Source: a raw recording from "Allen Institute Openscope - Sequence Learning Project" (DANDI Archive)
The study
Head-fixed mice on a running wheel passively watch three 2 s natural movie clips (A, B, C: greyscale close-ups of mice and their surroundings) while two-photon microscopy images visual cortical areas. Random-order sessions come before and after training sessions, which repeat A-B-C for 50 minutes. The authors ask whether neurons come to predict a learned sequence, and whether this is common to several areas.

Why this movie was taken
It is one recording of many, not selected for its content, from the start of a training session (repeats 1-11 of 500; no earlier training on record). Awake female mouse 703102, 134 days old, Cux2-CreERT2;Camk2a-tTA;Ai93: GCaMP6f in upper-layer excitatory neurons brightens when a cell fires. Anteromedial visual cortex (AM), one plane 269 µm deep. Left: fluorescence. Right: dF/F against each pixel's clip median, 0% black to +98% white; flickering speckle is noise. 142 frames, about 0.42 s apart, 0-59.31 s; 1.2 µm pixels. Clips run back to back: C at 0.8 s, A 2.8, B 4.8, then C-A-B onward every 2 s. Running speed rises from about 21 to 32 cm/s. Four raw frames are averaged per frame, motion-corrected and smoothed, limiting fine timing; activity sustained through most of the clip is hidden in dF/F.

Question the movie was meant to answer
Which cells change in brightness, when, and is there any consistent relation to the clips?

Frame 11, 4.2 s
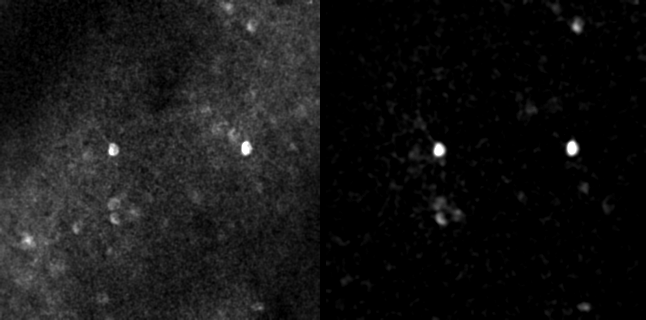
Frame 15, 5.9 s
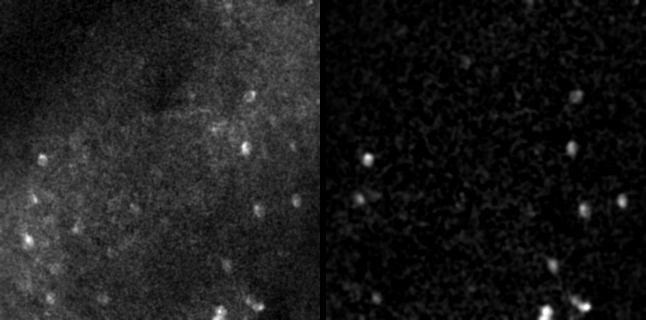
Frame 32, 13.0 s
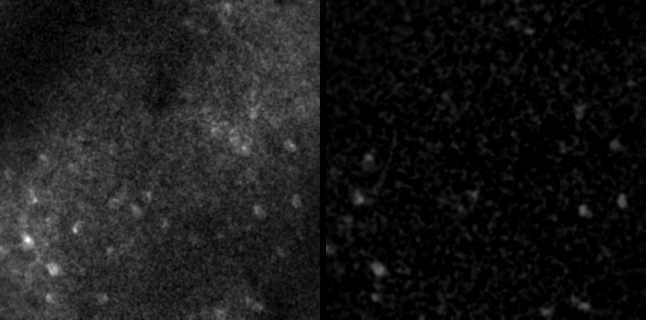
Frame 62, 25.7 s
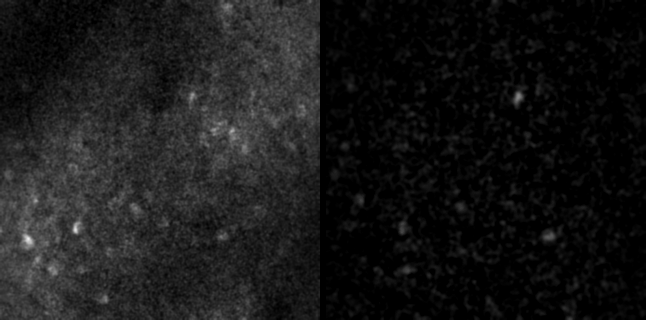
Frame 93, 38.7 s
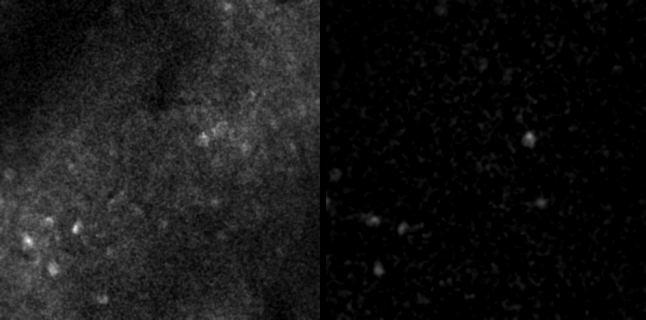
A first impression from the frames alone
An A response switches from weak to strong between the second and third repeats. Seen: the kymograph shows only faint signal near 3.4 and 9.7 s, then a saturating burst of about 2.5 s at 15 s, the longest of the series, followed by strong bursts in every later cycle. The change is a step rather than a gradual climb, while running is said to rise gradually. Inference: rapid potentiation, release from inhibition or an arousal change could gate the cell. The fine tissue pattern also shifts slowly over the first 15-20 s, so a soma moving into the plane is a serious alternative.

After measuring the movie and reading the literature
Two weak clip responses, then eight strong ones
In one recording, one spot of 14 usable cells answered one movie clip weakly twice and then strongly eight times, but what looks like the same cell a week later gave similarly weak answers at scattered times, so learning is not shown and ordinary variability is the likeliest reason.

Tests that the learning claim needs, and that cannot be run here, come first: axial position against a z-stack, pupil, the rest of this session, A shown without the sequence, and the first minute in other mice. None of the five other movies covers a session start.

What is seen is one spot, of 14 usable cells in this AM plane. Its peaks to clip A are 60 and 42%, then 93-110% eight times, the latter clipped by the display. A step fits better than a ramp (p about 0.04, not corrected for 14 cells). An A at -3.2 s came before the clip, so the change is between presentations three and four (inference). The spot probably holds two sources; in most fits only the upper steps cleanly, and the lower fails again at 26.8 and 50.8 s.

Focus was the reader's worry. The tissue texture does change slowly between about 9 and 33 s, more than in any other movie, and this overlaps the switch. But the spot's resting brightness was 328 and 357 in the gaps around the weak trials and 268-380 after 30 s, so it did not brighten as a soma entering the plane should. Depth itself was not measured, and drift may contribute to the cells that fade.

The most useful comparison is the same mouse a week later. Registration lands within 1 px of one of only 3 A-selective cells among 61 ROIs; a chance match within 3 px is about 0.0009. With the mouse still and clips in random order, its A peaks were 124, 114, 117, 49, 117, 85, 123, 52 and 89%, with no step (p = 0.39). So 2 of 9 trials are about as weak relative to the best as the two here (0.40 v 0.38). Identity is inferred, and this shows that such variability exists, not that it caused the early trials.

Sudden changes occur elsewhere: losses late in a V1 session, and one gain in a PM cell 23 min into a random-order session, 1 of 22 cells outside this movie. Against my reading, this first minute is less stable than the other movies: 7 of 14 cells step (5 down, 2 up) against 4 of 22. Adaptation, state and slight drift could each do this and are not separated. Only 1 of 14 cells gains at the stated repeat, so no population recruitment is claimed.

Movie responses with stable timing and unstable gain are published (PMC8397750, opened); so are within-session drift (PMC10849505) and state effects (PMC9481246). Left as new is one cell's ordering of weak trials. Shown: the amplitude change. Untested: potentiation, disinhibition, learning.

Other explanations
1. Session-start adaptation or arousal change with mixed signs (about 22%). For: 7 of 14 main-clip cells step (2 up, 5 down) against 2 of 13 in the other fixed-order movies and 2 of 9 in the random-order ones; running rises 21 to 32 cm/s. Against: running is smooth and already high; cells change after different repeats. Missing test: pupil data and other mice's first minutes (not available).
2. Focal shift (about 12%). For: static texture with active cells masked changes slowly from 0 to a plateau between about 9 and 33 s, 0.09-0.10 of pattern norm, the largest of six movies (others 0.005-0.066), overlapping the switch; resting brightness of several fading cells also falls, so it may explain part of the fading. Against for this cell: resting brightness of the upper source above local background was 328±22 (5-8.8 s) and 357±39 (10.5-14.7 s), against 347, 353, 293, 380 and 268 in gaps after 30 s; a soma entering the plane should brighten, and it does not. Lateral shift at most 0.25 px; the ring is visible in the weak trials. Counter-evidence: rest was higher, 504-566, just before the 2.8, 20.8 and 26.8 s onsets, probably residual firing, and masking cannot give a depth in micrometres. Missing test: z-stack or raw volume (not available).
3. Rapid stimulus-specific potentiation, sequence learning or disinhibition (about 6%). Needs: A without sequence at session start, the rest of the session, other mice. None can be run. Against: one cell, most other steps are losses, weak trials return a week later.
4. Neighbour contamination from (245,148): rejected, it was strongest at 3.4 s when the main spot was weak.

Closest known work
Nearest opened: PMC8397750 (selected passages): mouse V1 L2/3, repeated natural movies; episodes precise in time, unstable in gain across weeks, and responses variable across trials within a session. Same: fixed timing, changing gain. Left as new: only that this AM spot's weak trials were the first two in view, one case.
PMC10849505 (opened, selected passages): passive sequence learning in V1 L2/3, slow within-session representational drift, possibly bleaching, repetition suppression, adaptation or arousal. Differs: population, gradual.
PMC9481246 (opened, selected passages): natural-movie repeats; pupil and running affect similarity between repeats. Differs: no single-cell step in the passages read.
Not opened, abstracts only: PMC11383382 (stimulus-specific enhancement in running mice, over days), PMC8397766 (V1 drift across sessions), PMC7318612 (axial-motion artefacts need a reference volume).

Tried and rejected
Neighbour bleed-through (opposite timing). Lateral motion (at most 0.25 px). Soma out of plane early (resting brightness flat), though the texture test did detect a real slow drift. Bleaching or global gain (local neuropil median 1340-1355 throughout). Processing: display saturation compresses the step and cannot create it; four-frame averaging and smoothing spread but cannot suppress two trials selectively; the dF/F median is one constant per pixel, so it cannot create a step, and the step is present in the left fluorescence panel from which traces were taken; a one-minute excerpt missing the first A does limit the claim. A single plane leaves depth motion partly open. First NMF script failed, rerun. Late-template correlation is biased to late frames, replaced by an odd/even split.

